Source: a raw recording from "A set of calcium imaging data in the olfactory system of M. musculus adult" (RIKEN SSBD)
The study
Two-photon GCaMP imaging in living adult mice of olfactory sensory neurons and of mitral/tufted cell dendrites in olfactory bulb glomeruli, under controlled nasal airflow. Series vary airflow rate, odor, odor dilution, and periodic versus continuous airflow. Each movie is one trial.

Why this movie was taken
It is one trial with anisol (dilution 1:100, inferred from the file name) in a tracheotomized mouse. GCaMP3 reports calcium in mitral/tufted cells (dendrites in glomeruli, inferred). Artificial sniffing is inferred at one cycle per 0.6 s. Both panels show the same 509 x 509 µm field, 1.99 µm per pixel. Left: gray fluorescence, fixed contrast, lightly smoothed. Right: dF/F against the mean of 48-53 s, blurred by 4 µm; black no change, red +30%, yellow +80%, white +150% or more, blue -25%, cyan -50%. There are 88 frames, 0.429 s apart, each a 3-frame running mean, from 39.9 to 77.3 s of an 81 s recording. Stimulus times are not recorded; onset near 55 s is inferred from sampled trials of the series, and the offset is unknown. There is no motion or bleaching correction, so drift or focus change can appear as dF/F. Single sniffs are not resolved; fast flicker or banding may be aliasing. The fixed scale can clip strong signals.

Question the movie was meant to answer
Does fluorescence change during the odor trial, and if so where, when, in which direction and for how long?

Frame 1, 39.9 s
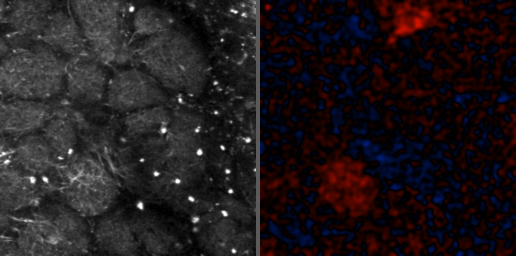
The field is the glomerular layer of the mouse olfactory bulb, where rounded territories roughly 50 to 140 µm across, separated by dim gaps, are individual glomeruli. In each, the axons of sensory neurons sharing one odorant receptor release glutamate onto the apical tufts of mitral and tufted cells, while periglomerular and short-axon cells restrain transmission. GCaMP3, inferred to be in the mitral/tufted cells, reports dendritic calcium entering through voltage-gated channels and NMDA receptors; fine branches are resolved in several glomeruli. The compact bright puncta are unidentified, perhaps strongly labelled or autofluorescent structures.

Because the trachea is opened, the pump rather than breathing draws air through the nose. The trial asks which glomeruli anisol recruits, in which direction and for how long.

About 15 s before the inferred onset, most glomeruli sit near their later baseline, but two stand out: a small one at the field's edge, about +15%, and a large one with conspicuous dendritic branches, about +10%. Since each change fills a single glomerulus, ongoing activity of its mitral/tufted cells is likelier than whole-field drift. Airflow acting on mechanosensitive sensory neurons could drive it; in earlier work airflow alone evoked responses in about half of the glomeruli at the sensory axons (cited in PMC13116878). Spontaneous bursting is the alternative. The faint decrease along the fibres beside the branched glomerulus could be lower activity or a focus change.

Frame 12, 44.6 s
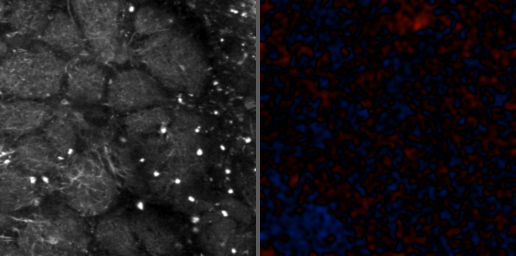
The mitral/tufted cells are already active glomerulus by glomerulus before the inferred odor onset, and in the branched glomerulus this activity looks rhythmic. Its tufts lose their calcium rise within about 0.9 s, return to about +3% at 41.6 and 42.9 s and faintly at 44.6 s, and dip near 40.8 and 43.8 s. The edge glomerulus fades over about 2.5 s and weakly reappears by 44.2-44.6 s, a small glomerulus left of the top-edge one rises about 5% at 42.9 s, and the lower-left glomerulus falls about 4% below its later mean.

The branched glomerulus's returns come every 1.3-1.7 s, close to the 1.5 s spacing that a 0.6 s sniff cycle takes on at this frame rate. Each artificial sniff may therefore be driving its tufts through airflow-sensitive sensory axons, with true swings larger than seen because frames are averaged. Intrinsic bursting shared among its tufts remains possible after so few cycles. The other glomeruli change more slowly and out of step, suggesting their own input or local periglomerular inhibition. Dendrites and puncta stay in place, so lateral drift is an unlikely cause. An odor response must outlast or exceed these fluctuations of a few percent.

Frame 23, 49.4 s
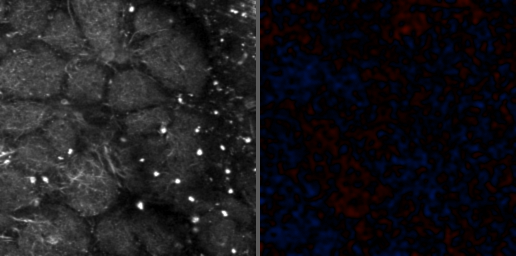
The mitral/tufted cells keep fluctuating glomerulus by glomerulus, with no sustained recruitment before the inferred odor onset. The branched glomerulus dips at 45.1-45.5 s, then peaks at 45.9, 47.6 and 48.9 s, each only 3-4% above its mean. Counted from 39.9 s, its peaks now make six intervals averaging 1.5 s, the spacing at which a 0.6 s sniff cycle should appear at this frame rate. Airflow-locked input, probably through mechanosensitive sensory axons, is therefore a better explanation than irregular intrinsic bursting.

Other glomeruli follow different courses. The edge glomerulus swings to about 5% below its mean at 46.3-46.8 s while the small triangular one left of the top-edge glomerulus rises by about 5%, so the tufts are not driven in step. The lower-left glomerulus stays 4-6% low from 44.6 to 46.3 s and largely recovers by 48.5 s. That slower course suggests a lull in excitation or periglomerular inhibition, with local focus change still possible. The smaller deviations after 48 s partly reflect overlap with the reference window.

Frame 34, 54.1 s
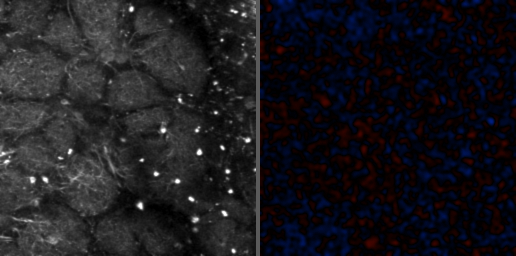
The mitral/tufted cells remain in their low-amplitude baseline state, and no glomerulus shows sustained calcium entry by 54.1 s, so anisol has not visibly recruited any of them yet.

The branched glomerulus keeps its rhythm, with small peaks at 50.6 and 51.9 s and a clearer one, about +5%, at 53.6 s. Over the 14 s watched, its peaks have come about every 1.5 s, as a steady 0.6 s sniff cycle should appear at this frame rate. Steady airflow-locked drive is now the likeliest cause: each sniff probably makes its sensory axons release glutamate, even without odor. The rhythm fills this one glomerulus, and is weaker in the lower-left one, which argues against movement of the whole bulb. Because frames are averaged, the tufts' true swing with each sniff is probably several times larger.

The small oval glomerulus above the branched one dips by about 5% at 52.4-52.8 s and is back at its mean by 53.2 s. The lower-left glomerulus is about 3% above its mean at 53.2 s and 2% below it at 54.1 s. These probably reflect short pauses, sniff-locked swings or local inhibition, though at this size noise is possible.

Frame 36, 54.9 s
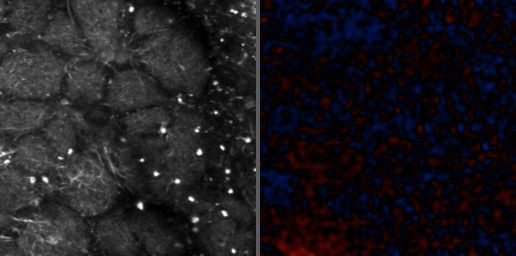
The mitral/tufted cells of the lower-left glomerulus are taking up a little calcium, possibly the first trace of the anisol response. Their tufts go from about 2% below the pre-odor mean at 54.1 s to about +4% at 54.9 s, reaching about +6% toward the field's edge. If odor has arrived, receptor axons are probably releasing glutamate onto these tufts, and the depolarised dendrites admit calcium. Each frame averages its neighbours, so part of this rise may belong to the next 0.4 s.

The change barely exceeds this glomerulus's recent wavering, and it comes 1.7 s after its last small peak, so it could also be another sniff-locked swing. The glomerulus at the left edge below the branched one's upper border falls by about 4%, and the top-edge glomerulus sits similarly low, both within the range of earlier baseline dips; nothing here requires early inhibition. The branched glomerulus dips weakly at 54.5 s, where the trough of its airflow-locked rhythm is expected, and returns to its mean. Only persistence would make the lower-left rise a convincing odor response.

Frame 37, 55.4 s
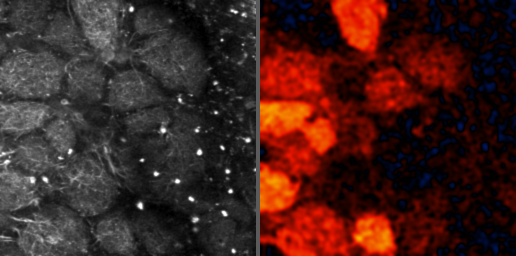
Anisol has now almost certainly reached the sensory neurons, because mitral/tufted tufts in many glomeruli admit calcium together. From 54.9 to 55.4 s, five glomeruli reach roughly +35-50%: the one at the top edge, two at the left edge, a small oval one beside the upper of these, and the one right of the lower-left glomerulus. The lower-left glomerulus, the large left one and the wedge-shaped one rise to about +20-25%. The branched glomerulus stays near its mean despite its baseline rhythm, as do the upper-left corner, the square glomerulus and the one left of the top-edge glomerulus.

Sharp glomerular borders and the spared neighbours argue against a focus shift. Graded receptor affinity probably sets this pattern: receptor axons release glutamate, and external tufted cells may amplify it. Because of frame averaging, most of the rise may belong to the next 0.4 s and be underestimated.

The left-edge dip at 54.9 s did not herald lasting inhibition, since that glomerulus is now among the strongest, and the lower-left glomerulus's early rise did not predict its rank.

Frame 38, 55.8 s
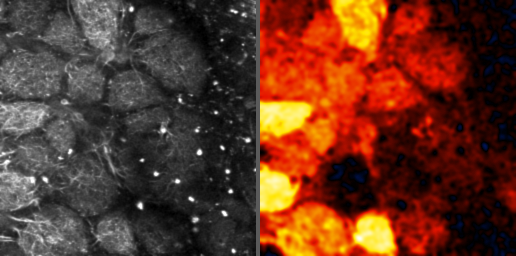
The mitral/tufted cells are still taking up calcium as the anisol response strengthens and recruits more glomeruli. The two left-edge glomeruli and the one right of the lower-left glomerulus roughly double to about +100-105%, and the top-edge one reaches about +70%.

A second group joins later. The square glomerulus, right of the large left one, goes from almost no change at 55.4 s to about +45%, and a small one left of the top-edge glomerulus from none to about +40%. Lower receptor affinity, slower odor arrival in part of the nose, or the next artificial sniff could delay them; frame averaging probably makes their true rise steeper and slightly later. The small oval glomerulus climbs less than the other early responders, from about +40% to +55%, so its input may already be levelling off through receptor adaptation or inhibition.

The branched glomerulus remains unrecruited, within a few percent of its mean, as its surroundings brighten; neither odor excitation nor suppression is yet clear there. The upper-left corner now rises to about +15%, so its apparent sparing was partly delay.

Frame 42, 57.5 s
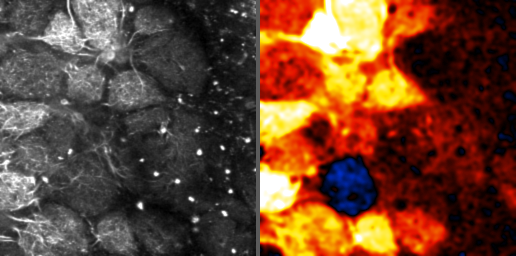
The bulb is now splitting anisol's initially broad drive into sustained excitation, brief excitation and suppression. Mitral/tufted tufts in the late-recruited glomerulus left of the top-edge one gain calcium fastest, passing about +150% by 57.1 s, where the scale clips; the lower left-edge one and the one right of the lower-left glomerulus reach the same limit from 56.2 s. The wedge-shaped glomerulus rises to about +100% and begins to ease.

Others turn over quickly. The small glomerulus right of the lower-left one falls from its clipped peak to about +90%, and the square one from about +115% at 56.7 s to +80%. The large upper-right glomerulus loses its roughly +27% rise by 57.1 s, and the small oval one falls from about +60% to +12%. Since strong as well as weak responders fade, response size does not set duration. Receptor-specific adaptation, or periglomerular and short-axon inhibition, could end the calcium entry.

The branched glomerulus drops from about +4% at 56.7 s to -8%, the start of suppression. Reduced glutamate release from its sensory axons or lateral inhibition could silence its airflow-driven activity. The fall stops at this glomerulus's border while its branches stay in place, which argues against a focus shift.

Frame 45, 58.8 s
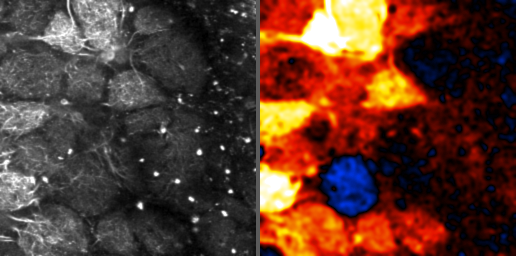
The mitral/tufted cells are separating further into lasting and brief responders while anisol is probably still present. The square glomerulus falls from about +80% to +30%, mostly by 58.4 s, and the small glomerulus right of the lower-left one from about +90% to +40%. The wedge-shaped, top-edge and neighbouring clipped glomeruli stay high, as does the lower left-edge one, near +135%; the upper left-edge one eases to about +100%. Odor removal alone would not easily spare these, so adaptation of particular receptor neurons, or glomerulus-specific inhibition, is likelier. The falls are fast enough that calcium entry must have dropped sharply, leaving extrusion and GCaMP3 unbinding to dominate.

The branched glomerulus deepens from about -8% to -14%, so its suppression outlasts some neighbours' excitation. The upper-right glomerulus is back at its pre-odor mean, so its response was a brief onset transient; the patchy decreases elsewhere are near noise.

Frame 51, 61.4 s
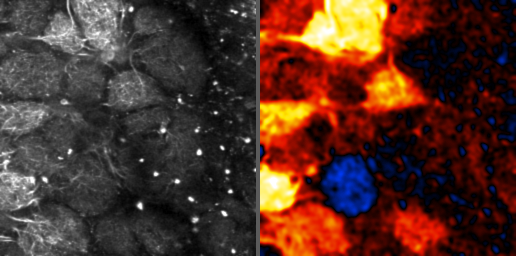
The mitral/tufted cells have settled into a slowly declining response with stable suppression, in which each glomerulus keeps its own time course. Tufts of the small glomerulus right of the lower-left one lose most of their remaining calcium rise, from about +40% to +9%, mostly by 60.5 s, while the weaker one beyond it stays near +30%. The square glomerulus also fades to about +10%. Duration again does not follow peak size, so receptor-specific adaptation or local inhibition fits better than a simple loss of weak responses.

The clipped glomerulus left of the top-edge one drops slowly below +150%, the wedge eases to about +65%, the upper left-edge one to about +75% and the lower left-edge one to about +115%. Gradual receptor adaptation with anisol still present probably explains this, though slow odor clearance cannot be excluded.

The branched glomerulus holds at about -13 to -17%, so suppression is tonic rather than a transient at onset. Persistently reduced sensory input or continuing inhibition could maintain it. In other mice, suppressed mitral/tufted calcium signals were nearly always accompanied by reduced glutamate signals (PMC8059884), which favours reduced input without showing it here.

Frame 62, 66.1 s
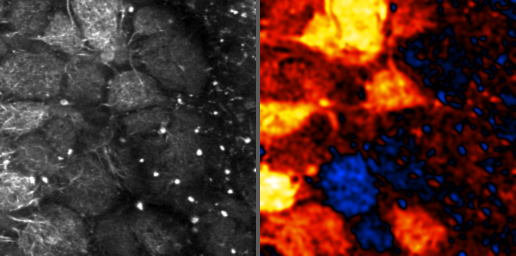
Anisol's effect on one glomerulus is reversing from excitation to mild suppression. The small glomerulus right of the lower-left one, whose mitral/tufted tufts peaked above +140% and then faded, crosses its pre-odor mean by about 63 s and reaches about -5% by 66.1 s, forming a distinct territory below baseline. Adaptation of its odor response alone should mainly return it towards baseline, so added inhibition, or sensory drive below the resting level, is likelier; for so shallow a change, slight focus change is not excluded. The weaker glomerulus beside it creeps the opposite way, from about +30% to +38%, which bleaching would not produce.

The glomerulus left of the top-edge one falls to about +75% and the wedge to about +55%, while both left-edge glomeruli nearly hold. With no collective decay, odor is probably still being delivered.

The top-edge, wedge and left-edge responses carry a ripple of 4-5% about every 1.5 s, the aliased imprint of the 0.6 s sniff cycle, so receptor axons are probably still delivering glutamate with each sniff. The branched glomerulus stays near -15%, and its own ripple has shrunk to about a third of its pre-odor size since 59 s. Anisol has thus reduced its airflow-driven activity, by lowering sensory drive or by inhibiting its tufts.

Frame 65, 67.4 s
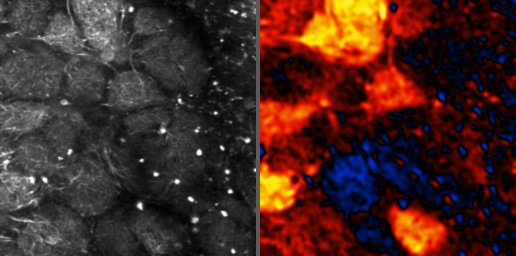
Mitral/tufted cells across several glomeruli are now losing calcium together, probably the start of anisol's offset. Little changes until 66.6 s. Then, mostly between 67.0 and 67.4 s, the upper left-edge glomerulus falls from about +60% to +40%, the lower left-edge one from about +105% to +70%, and the lower-left one from about +33% to +15%; the wedge and the large left glomerulus also ease. Falling receptor input would let extrusion and GCaMP3 unbinding dominate. Frame averaging blurs the exact onset.

The branched glomerulus recovers from about -14% to -8%, as expected if its sensory input is returning or its inhibition lifting. The top-edge glomerulus and its left neighbour fall less, to about +70%, perhaps because their receptors still detect residual odor.

Meanwhile, the glomerulus that had been creeping upward accelerates from about +38% to +50%. Release from periglomerular inhibition or an off-response of its receptor neurons could explain this, though its earlier rise means offset is not the only cause. Its opposite course argues against a uniform focus or bleaching effect.

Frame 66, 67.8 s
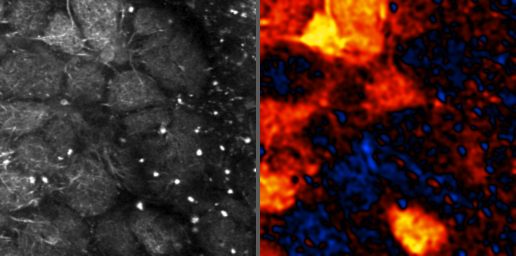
The bulb is leaving its odor state: anisol-driven excitation is collapsing in more glomeruli while others rise as odor leaves. Tufts of the large top-edge glomerulus now fall from about +70% to +50%, and the lower left-edge ones from about +70% to +50%. The smaller glomerulus left of the top-edge one instead climbs from about +70% to +83%, and the upper-left corner rises slightly too, so residual odor or slow clearance no longer explains them; release from inhibition or a receptor off-response is likelier. The late-rising glomerulus gains further, to about +60%, strengthening that case.

The lower-left glomerulus drops from about +15% to -4%. That is still within its baseline wavering, so post-odor inhibition is not yet needed.

The branched glomerulus recovers to about -4%, and the small suppressed one reaches baseline. Odor-dependent suppression is therefore ending in both, whether sensory drive is returning or inhibition lifting. Fibres beside the branched glomerulus move the other way, from about -9% to -16%. They were near baseline late in the odor, so this is a new fall rather than slow recovery. The branches nearby stay in place, which favours lower calcium in these processes over lateral movement, though a local focus change is possible.

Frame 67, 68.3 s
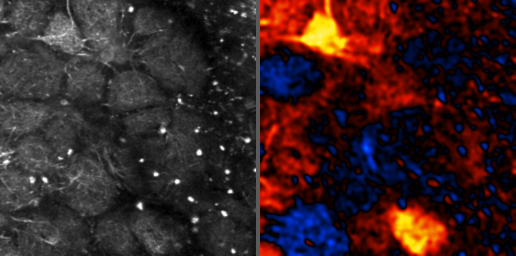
Anisol-driven excitation is still collapsing, and a second phase of suppression is emerging as the first ends. Mitral/tufted tufts of the large top-edge glomerulus fall from about +50% to +19%, and the lower left-edge ones drop similarly, leaving their remaining signal mostly in strand-like processes. The glomerulus left of the top-edge one still climbs, to about +89%, and the upper-left corner also stays raised, so both look like transient off-rises rather than slow clearance.

The lower-left glomerulus deepens to about -11%, and the large left glomerulus below the upper-left corner drops from its mean to about -8%. Both dips fill their glomeruli and exceed their earlier wavering, favouring true post-odor suppression. A post-odor pause in sensory firing or periglomerular inhibition could cause it. The fibres beside the branched glomerulus also reach about -20 to -25%.

The branched glomerulus itself is within about 2% of its mean, ending roughly 10 s of suppression. The small odor-suppressed one rises to about +13%, the start of a possible rebound, while the late riser levels off near +60%.

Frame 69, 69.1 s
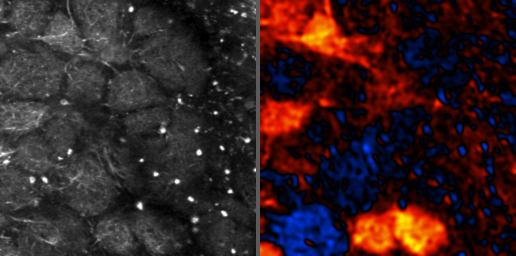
A post-odor after-response is now strong in one glomerulus, while the remaining anisol-driven excitation decays. Mitral/tufted tufts of the small glomerulus right of the lower-left one, mildly suppressed late in the odor, climb from about +13% to +30% at 68.7 s and +45% by 69.1 s. Release from inhibition could let them burst through intrinsic currents, as external tufted cells can; renewed sensory input is also possible. The late riser beside it had climbed earlier and now turns down, so the pair is not driven in step.

The upper left-edge glomerulus rises again too, from about +14% to +33%, within sharp borders. It was excited by odor, so prior suppression is not required for an after-response.

The glomerulus left of the top-edge one falls from its post-odor peak of about +89% to +54%; having risen as odor excitation collapsed elsewhere, it made a brief off-response rather than a delayed decay. The lower left-edge one nears baseline. The large left glomerulus returns to its mean, but the lower-left one stays near -12%. The branched glomerulus is about 4% below its mean, no more than its baseline rhythm produces.

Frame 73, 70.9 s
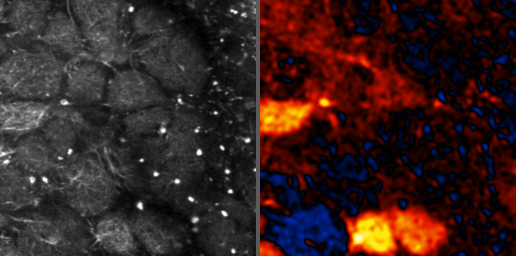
Post-odor activity is growing in two glomeruli while the last anisol-driven excitation decays elsewhere. Mitral/tufted tufts of the small glomerulus right of the lower-left one climb from about +45% to +75%, roughly half their odor-evoked peak, so this is a substantial after-response rather than a return to baseline. The late riser touching it declines from about +56% to +45%, suggesting separate drives, probably each glomerulus's own sensory input or tufted-cell bursting.

The upper left-edge glomerulus rises from about +33% to +59%, and a compact body just beyond its border brightens in step, from about +35% to +80%. The same body had risen to about +80% with odor and fallen with this glomerulus at offset. This is probably a juxtaglomerular soma, perhaps an external tufted cell with its tuft there, so not all the compact bright bodies are inert labelling.

The glomerulus left of the top-edge one drops to about +15%, mostly by 70.4 s. The branched glomerulus is near its mean, while the lower-left one remains near -8% and the fibres beside the branched glomerulus recover nearly fully. Suppression therefore ends at different times in different places.

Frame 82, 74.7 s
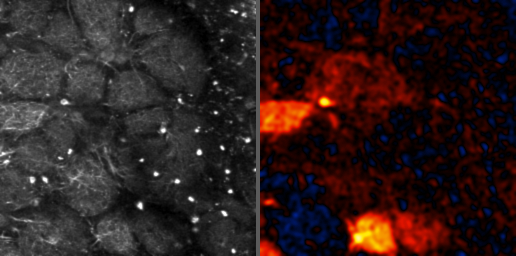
Post-odor activity is subsiding slowly from about 72 s, without the collective collapse seen at odor offset. Mitral/tufted tufts of the upper left-edge glomerulus hold near +55-60% until about 72.1 s, then ease to about +45%. The small glomerulus right of the lower-left one declines to about +57%, and the late riser to about +20%. Calcium clears faster than this elsewhere in the movie, so firing probably continues at a falling rate, sustained by tufted-cell bursting or residual sensory input.

The presumed juxtaglomerular soma climbs to about +90-95% and stays there as its neighbouring tuft fades. The pairing at 70.9 s is therefore less secure: a soma may clear calcium more slowly than thin dendrites, or this one may serve another glomerulus.

The branched glomerulus, now at or slightly above its mean, peaks again at 71.7, 73.0-73.4 and 74.7 s, about every 1.5 s and as strongly as before odor. Its airflow-locked drive has thus returned, which fits suppression of that drive by anisol rather than damage or a lasting focus change. The lower-left glomerulus recovers to about -3%, so its suppression has outlasted offset by roughly 5-7 s. The square and wedge glomeruli keep a rise of about 10%.

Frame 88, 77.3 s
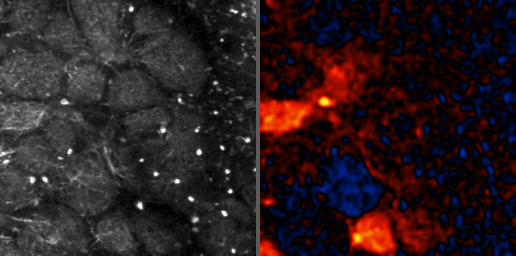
The mitral/tufted cells are returning to their pre-odor state about 10 s after the probable offset, with airflow-locked activity in the branched glomerulus and fading after-responses elsewhere. Its tufts dip at 75.5 s, peak at 76.0-76.4 s and fall to about -7% in the last frame. This is half the depth of its odor-period suppression and falls where the trough of its 1.5 s rhythm is expected; the final frame is averaged less than the others, so the swing shows more fully. A renewed inhibitory bout is therefore not needed, and sustained duration is what distinguishes the anisol effect.

The lower-left glomerulus stays near -6% until 76.8 s and is close to its mean at 77.3 s, although one frame does not establish full recovery.

After-responses keep fading: the small glomerulus beside it falls to about +36%, the late riser to about +12% and the upper left-edge tuft to about +40%, while the presumed soma stays near +90%. The wedge approaches its mean while the square glomerulus edges up to nearly +20%, a late rise of unknown cause. The record ends before full recovery.

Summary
In each glomerulus, sensory axons sharing a receptor excite mitral/tufted dendrites, while local interneurons can restrain them. GCaMP3 (cell type inferred) reports the dendritic calcium. Before odor, most glomeruli fluctuated by a few percent, and the branched one rippled about every 1.5 s, the aliased imprint expected of the 0.6 s sniff cycle, probably airflow-driven input. At 55.4 s many glomeruli admitted calcium together, and by 56-57 s the strongest reached +150% or more. The response then diverged. Some glomeruli stayed high to about 67 s, others faded within 2-6 s, and the branched one was suppressed by about 15% and lost most of its ripple. One small glomerulus went from above +140% to about -5% by 66.1 s. This probably reflects receptor affinity, adaptation and local inhibition, which the movie cannot separate. Between 67.0 and 68.3 s much of the excitation collapsed, suggesting odor offset. The lower-left glomerulus then fell to about -12%, while others rose: one left of the top-edge glomerulus briefly, the small one to about +75% by 70.9 s. These after-responses faded slowly but incompletely by 77.3 s.

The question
Yes, fluorescence changes, in both directions. The movie shows clearly where and when, but only partly why. Excitation begins at about 55.4 s (a trace at 54.9 s is doubtful). It is strongest in the glomerulus left of the top-edge one, the lower left-edge one and the small one right of the lower-left one, which clip, followed by the upper left-edge and top-edge glomeruli (57.5 s). It lasts from about 2 s to 12 s or more. The branched glomerulus is suppressed from about 57.5 to 68 s. After the probable offset, changes of both signs continue (68.3-77.3 s). Sharp glomerular borders, opposite changes in neighbours and lateral drift of no more than about 1 µm argue against drift, focus or bleaching as the main cause. Anisol as the cause is inferred: stimulus times are unrecorded and there is no blank trial. Clipping hides the largest peaks.

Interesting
1. The branched glomerulus follows the sniff cycle before odor, is suppressed for about 10 s with its ripple cut to about a third, then regains the ripple. Anisol may reduce its airflow-driven sensory input or recruit lateral inhibition. In other mice, suppressed mitral/tufted signals nearly always came with reduced glutamate signals (PMC8059884), favouring the first. I am fairly confident of the suppression and rhythm, not of the cause. Faster imaging, airflow-off and blank trials, and sensory-axon or glutamate imaging would test this.

2. The small glomerulus right of the lower-left one is excited, then slightly suppressed, then active again at about half its odor-evoked peak; its neighbour climbs from late in the odor, and the one left of the top-edge glomerulus rises briefly at offset. These could be rebound or receptor off-responses that signal odor ending. I am confident of the sequence but unsure of the mechanism. Varying odor duration while imaging axons and tufts together would help.

3. A compact body beside the upper left-edge glomerulus rises to about +80% with odor, falls at offset and rises again with the tuft by 70.9 s, then stays near +90% as the tuft fades. It may be an external tufted cell sustaining the after-response. My confidence is low; z-stacks, single-cell filling and targeted recording could identify it.

